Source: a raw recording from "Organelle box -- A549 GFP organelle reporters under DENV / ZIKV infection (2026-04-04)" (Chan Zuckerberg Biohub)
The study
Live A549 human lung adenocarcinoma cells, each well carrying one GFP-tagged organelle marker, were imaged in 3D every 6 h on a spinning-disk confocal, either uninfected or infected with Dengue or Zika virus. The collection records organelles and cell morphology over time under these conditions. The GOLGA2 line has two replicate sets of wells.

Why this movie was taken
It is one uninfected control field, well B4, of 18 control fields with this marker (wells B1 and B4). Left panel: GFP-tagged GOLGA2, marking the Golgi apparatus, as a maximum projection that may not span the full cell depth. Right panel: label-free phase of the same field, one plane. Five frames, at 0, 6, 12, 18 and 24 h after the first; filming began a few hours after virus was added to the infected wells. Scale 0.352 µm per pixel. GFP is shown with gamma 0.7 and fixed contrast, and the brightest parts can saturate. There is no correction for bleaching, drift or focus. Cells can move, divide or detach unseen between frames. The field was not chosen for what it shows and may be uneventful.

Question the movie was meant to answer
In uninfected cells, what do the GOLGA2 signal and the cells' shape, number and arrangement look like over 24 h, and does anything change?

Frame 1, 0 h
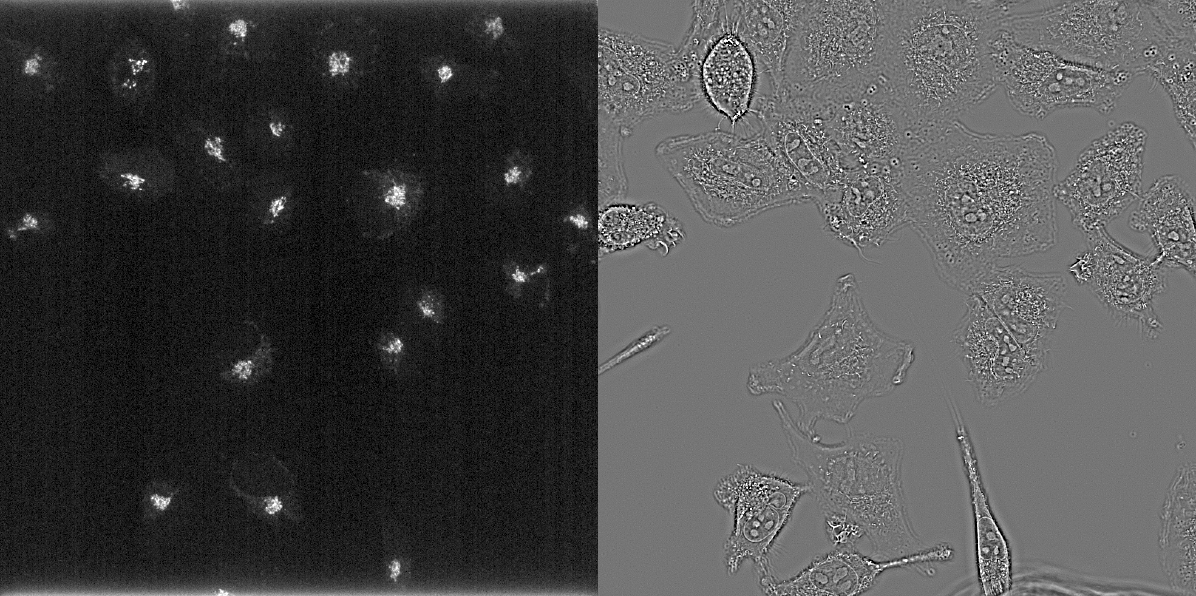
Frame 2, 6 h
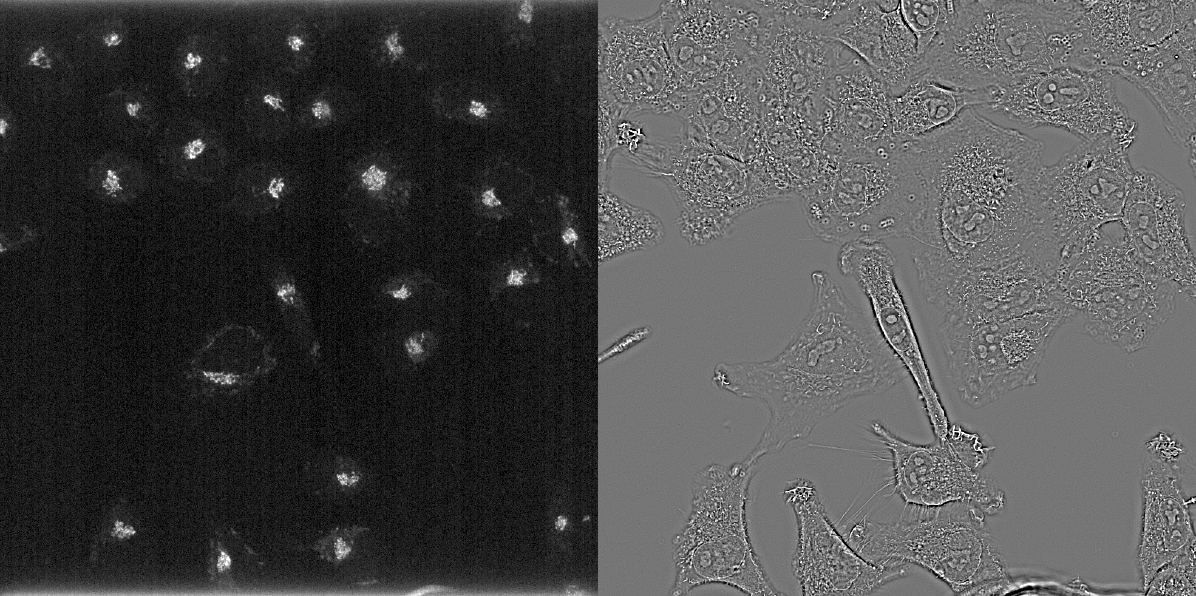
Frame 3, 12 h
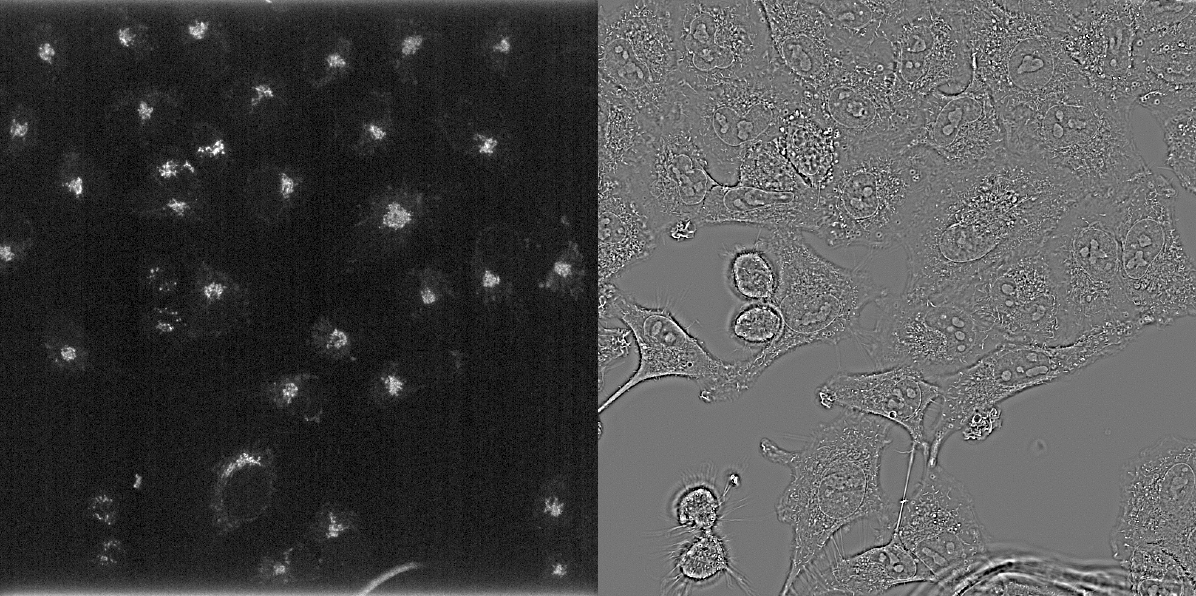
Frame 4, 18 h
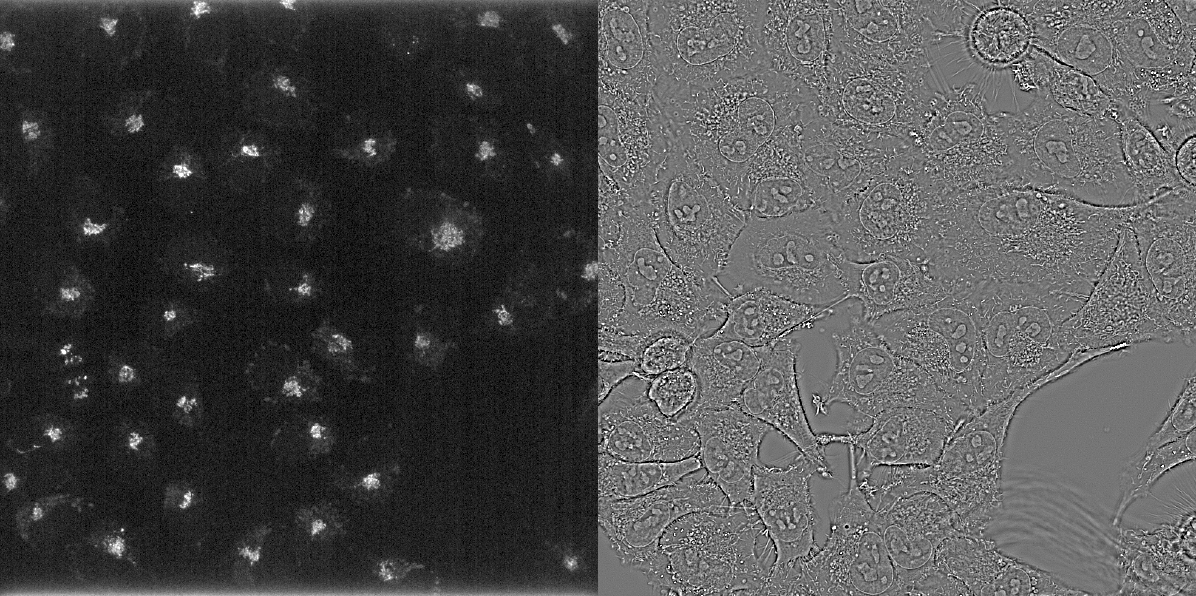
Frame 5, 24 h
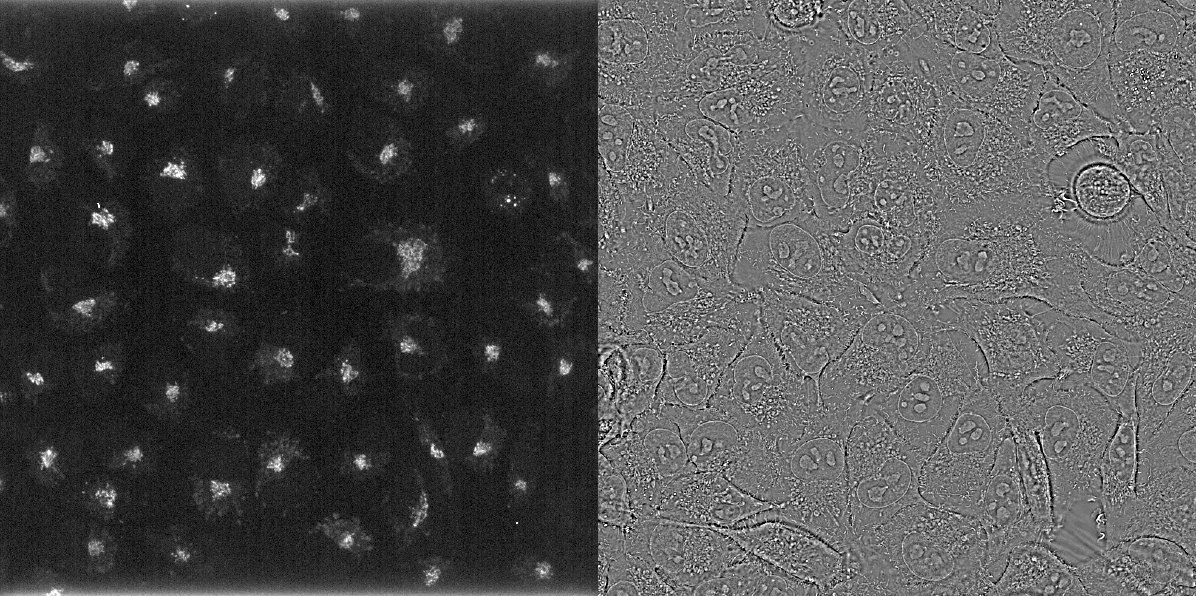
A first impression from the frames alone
Each late-mitotic sister holds two separate groups of GOLGA2 spots, one at the far pole and one facing its partner. Seen: in all three pairs, each sister has a distal and a partner-facing group of spots. Established: mitotic Golgi remnants gather near spindle poles, and in other mammalian cells Golgi pieces can also appear beside the midbody before they merge. Inference: each daughter inherits two pools that later join into one ribbon, and the inner pool may supply membrane near the cleavage site. The repeat across three pairs makes chance spacing less likely, though three is few and no pair was followed to its end.

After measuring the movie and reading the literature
Dividing cells' daughters each hold two Golgi clusters
In all three dividing pairs in this field, each daughter holds one clump of Golgi at its far end and one facing its sister, a known stage of Golgi rebuilding that appears in many but not all pairs in other fields.

Tests that could not be run come first. No pair could be followed, no full-depth stack was available, and no label showed chromatin, centrosome or midbody. Merging of the groups, their neighbours, and any supply of membrane to the cleavage site are therefore untested.

What is seen is clear. When a mammalian cell divides, its Golgi breaks up and is rebuilt in each daughter. In all three rounded pairs of this movie, six of six sisters carry one group of GOLGA2 spots at the far end and one facing the partner. Profiles give four peaks per pair, with the inner ones 2.0-5.3 µm and the outer ones 7.8-10.9 µm from the midpoint. In six of six, the groups separate better along the division axis than across it, a result that survived moving the hand-placed centres.

The layout appears in four of five other movies, including a dengue-well field; the Zika-well field had no pair to test. It is not universal: seven of twelve further pairs show it, one of these by eye only, and five do not clearly. Different stages may explain this, but that is inference.

Over 14 measured pairs, axial beat lateral in 27 of 28 sisters and the best axis lay under 45° in 23 of 28. Random axes would rarely do so well (p about 0.0004, pairs as units). Several results count against a simple reading. Two groups alone prove little, since unpaired mitotic cells split as well. Seven of 28 axial splits do not exceed the value for even spread, five sisters are misaligned, and seven have more signal inside than outside.

The projection could contribute. It flattens depth and may miss part of the cell, so a shell of spots could look bipolar. Simulated shells favoured the axis only 52.5% of the time, but a shell with unseen sides was not excluded. Gamma and possible saturation make the shares approximate. Averaging along profiles did not create the groups, which are visible in raw crops.

The best explanation is ordinary Golgi rebuilding at the end of mitosis, at about 90%. The nearest paper opened, PMC4679863, says that two ribbons form on opposite sides of each daughter's nucleus, the larger by the centrosome and the smaller near the midbody, before they fuse. PMC5879097 draws the same stage. The primary papers could not be opened, and the record is silent. What is left as new is only live examples in A549 cells. The observation is real and the event already known; the membrane-supply idea stays a guess.

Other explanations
(1) Evenly spread or shell-like spots that look bipolar in projection, about 6%: one main-movie sister looks partly ring-like, and 7 of 28 axial splits do not exceed the even-spread value. Simulated shells gave axial over lateral in 52.5% and best axis under 45° in 44.5%, against 27 of 28 and 23 of 28 seen. The simulation used round cells and cannot rule out a shell whose sides are missing from the imaged depth. (2) Chance clustering of few fragments, about 2%: sparse mitotic cells do split into two groups by chance, but their alignment with the partner in 6 of 6 sisters argues against it. (3) Noise, striping or saturation, under 1%: groups are compact, well above background and inside the cell outlines; edge glare spoils one outside pair. (4) Dying rounded cells, about 1%: smooth joined partners, unlike blebbed cells in infected wells.

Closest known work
Nearest opened: PMC4679863, a review stating that at telophase two distinct ribbons form on opposite sides of the nucleus in each daughter, the larger by the centrosome and the smaller near the midbody, and that the smaller migrates and fuses with the larger. Same layout and same usual size order; differs in being a review passage without A549 data. PMC5879097 (opened): Figure 2 caption says two Golgi elements reform in each daughter, one near the midbody and one near the centrosome. Left as new: only live A549 examples. PMC2442215 (Goss and Toomre 2008) and PMC1356606 (Altan-Bonnet 2006), primary sources cited there: tried, not in the open collection. Gaietta 2006 'Golgi twins' is recalled from memory and was not returned by a search. PMC10941482, PMC6664238 and PMC4756281, opened: the passages read do not describe the two-element layout.

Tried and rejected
Two peaks or two groups as a sufficient test: rejected, because unpaired mitotic cells give them too. Even shell: tested by simulation, disfavoured by alignment but not excluded for every sister. A virus link: not pursued, as the layout is in three other control fields and a dengue-well field. Two widely spaced round cells in the dengue-well field (frame 3) left out as uncertain sisters. One edge pair kept by eye only because glare swamps its profile. Corrected from the first draft: outer peaks are higher in 6 of 6, not 4 of 6. Could not be run: following a pair, full-depth stacks, and chromatin, centrosome or midbody labels.

